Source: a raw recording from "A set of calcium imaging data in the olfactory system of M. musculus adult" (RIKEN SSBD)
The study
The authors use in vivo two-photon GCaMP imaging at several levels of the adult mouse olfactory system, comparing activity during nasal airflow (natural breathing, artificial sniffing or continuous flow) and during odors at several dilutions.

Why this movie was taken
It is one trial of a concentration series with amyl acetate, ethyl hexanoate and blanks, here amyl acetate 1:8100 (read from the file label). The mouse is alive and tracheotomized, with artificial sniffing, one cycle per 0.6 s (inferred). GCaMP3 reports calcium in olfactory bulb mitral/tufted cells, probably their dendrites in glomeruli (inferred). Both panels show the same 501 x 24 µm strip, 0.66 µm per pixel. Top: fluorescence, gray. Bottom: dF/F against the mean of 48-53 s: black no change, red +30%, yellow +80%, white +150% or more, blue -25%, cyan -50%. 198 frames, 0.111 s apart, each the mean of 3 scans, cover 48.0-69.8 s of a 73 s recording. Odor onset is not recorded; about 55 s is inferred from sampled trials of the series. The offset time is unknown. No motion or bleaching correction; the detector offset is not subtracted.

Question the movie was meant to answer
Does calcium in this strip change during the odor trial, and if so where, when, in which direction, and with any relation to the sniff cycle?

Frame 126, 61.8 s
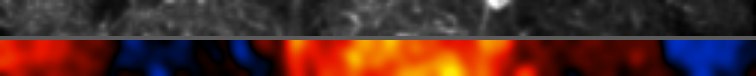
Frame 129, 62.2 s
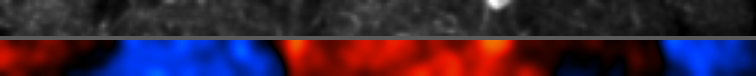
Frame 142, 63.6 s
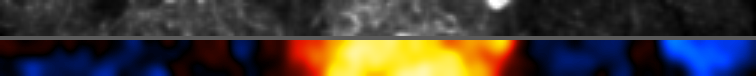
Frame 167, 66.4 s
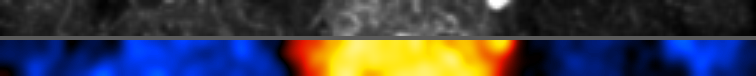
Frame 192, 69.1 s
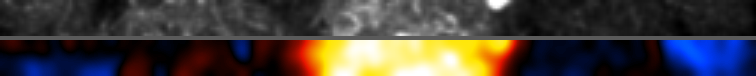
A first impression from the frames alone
A second excitation, as strong as the odor-onset peak, builds in sniff-paced steps and plateaus for seconds after the probable odor end. Seen: the mid-strip peaks by about 55.7 s, falls to about +10-15% in its troughs by 59.2 s, then re-ignites at 61.8 s. It climbs through 62.9, 63.6 and 66.0 s to about +110-150% and is still there at 69.8 s. Established: bulb neurons can show off-responses and rebound. A rebound that equals the on-response and grows for about 4 s is not explained by the background. Inference: (a) release from inhibition that masked excitation during odor; (b) a self-sustaining local state; (c) a very sensitive glomerulus whose input was adapted or blocked at full odor and recovered as residual odor thinned. In (c) the late plateau should resemble the main response to weaker dilutions. Odor offset is inferred, so lingering odor remains open.

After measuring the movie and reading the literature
Smell-map unit fires strongly after odor ends
In one trial in one mouse, a unit of the brain's smell map faded during an odor, then climbed back to its initial strength around the time the odor apparently ended and stayed there for at least four seconds; three trials with a second odor showed a weaker late rise, and a no-odor trial showed none.

What cannot be tested comes first. There is no odor record, no repeat or other dilution of amyl acetate, and no measure of sensory input or inhibition. The cause is therefore inferred.

What is seen is firm. In the single amyl acetate trial, one mid-strip region, probably one glomerulus, peaks within a second of odor onset, fades to about a quarter, then climbs over about seven sniffs to the same level (cycle mean about 2.3 both times) and is still near it at 69.8 s. The image moves by no more than 0.2 px, the region does not saturate, and other regions are at or below baseline. Scan averaging and smoothing cannot create a rise lasting seconds; the excerpt hides its end.

A late rise occurs in 4 of 4 odor trials and 0 of 1 blank, but reaches onset strength in 1 of 4. In three ethyl hexanoate trials it is 0.49, 0.30 and 0.20 at 1:900, 1:2700 and 1:8100. All come from one mouse and one strip.

Odor probably ends near 61.7 s: a right-hand region in the blank is depressed from about 55.4 to 62.0 s, and ethyl hexanoate responses fall at about 61.7 s, or later in the one trial that also started later.

I favour a rebound as suppression or adaptation lifts (50%). In 3 of 3 ethyl hexanoate trials activity reaches or passes below baseline before rising, and onset responses grow with dose, so thinning residual odor acting on a blocked glomerulus fits them poorly. For amyl acetate it remains a serious rival (30%): there is no dip, the rise begins slightly before 61.7 s, and sniff phase drifts gradually during the odor rather than switching.

The plateau is strongly sniff-modulated, against a self-sustaining state alone. Its phase returns to the pre-odor value in amyl acetate (-68 versus -72 degrees, about 20 degrees uncertain), but in the other 3 of 4 odor trials it is 20-25 degrees later than before odor. The idea that odor-free airflow drives the plateau with raised gain therefore rests on one trial, and indicator nonlinearity could contribute; I give it 12%.

The nearest paper opened, PMC3578271, already reports OFF responses to isoamyl acetate and rebound firing in juxtaglomerular neurons. What may be new is an ON-fade-ON glomerular response with an equal, seconds-long second phase. Patterson et al. 2013, on an odor afterimage, could not be opened and may already show it; the likely source paper was also unavailable. I class this as a new case of a known kind.

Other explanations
(1) Sensitive glomerulus limited at full odor and re-excited as residual odor thins (reader's c): about 30% for the Aa trial. For: onset response decays to a quarter; no dip; rise starts slightly early; phase drifts smoothly. Against, in Ehx only: onset peak grows with dose (1.40, 1.88, 2.03), so no block is visible, and 3 of 3 trials reach or pass below baseline first, which monotonic clearance does not easily give. Ehx onset phase hardly changes over 9-fold dilution (-13, -16, -10 deg) while late phase is -45 to -56. Not tested in Aa.

(2) Second, prolonged or leaking delivery: about 8%. Against: other Aa-responsive regions are at or below baseline late; no rise in the blank. Not excludable without an odor record.

(3) Self-sustaining local state alone (reader's b): about 5%. Against: deep sniff modulation (1.54-2.90). Not raised in the following blank after allowing for display scale (F0 ratio 1.76 versus 1.87-2.3 elsewhere).

(4) Motion, focus, bleaching or display artefact: about 2%. Drift is small and other regions do not follow.

Remaining 5%: other causes.

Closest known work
Nearest opened: PMC3578271 (passages read). Mouse juxtaglomerular neurons have calcium OFF responses locked to odor offset (isoamyl acetate), and some odor-inhibited cells rebound above baseline. Same: excitation after odor end. Differs: transient, in juxtaglomerular cells. Left as possibly new: an ON-fade-ON glomerular response in which the second phase equals the first and lasts over 4 s, seen in 1 trial.

PMC3761593, Patterson, Lagier & Carleton 2013: tried, not in the open collection, not read. Title says odor representations 'persist as an odor afterimage'; cited for afterimages in PMC4672005. It may already show this.

PMC8059884 (passages): glutamate onto mitral/tufted dendrites shows slow rises and increases that return slowly after offset. No second climb in passages read.

PMC6397952 (passages): mitral/tufted cells signalling concentration decrements. Differs: spikes, concentration steps.

PMC3610170 (passages): apparent offset responses in awake mice from sniff bursts. Differs: here sniff frequency is fixed (1.664-1.670 Hz).

PMC11908152 (opened, offset terms searched): non-monotonic glomeruli; no offset passage found.

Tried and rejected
- Global brightness, drift, saturation: rejected for MID.
- Valve or airflow switch alone: 1 blank shows no MID rise.
- Soma plateau as independent evidence: dropped, it clips.
- Onset/late map correlation as evidence of identical elements: dropped. Odor trials give r 0.62-0.67 but the blank gives 0.42.
- Comparing absolute sniff phase between movies: dropped, free-running clock. Aa phases carry about 20 deg uncertainty (fitted frequency; tuft phase itself drifts from -13 to -29 deg late).
- Another Aa dilution: refused.
- Raw-data processing: each frame averages 3 scans (0.111 s, about 5.4 frames per sniff), with light smoothing; neither can create a rise lasting seconds. The strip is one plane without projection. The excerpt stops at 69.8 s, so the end of the plateau is unknown. dF/F baseline choice cannot make it, as it is present in raw gray.

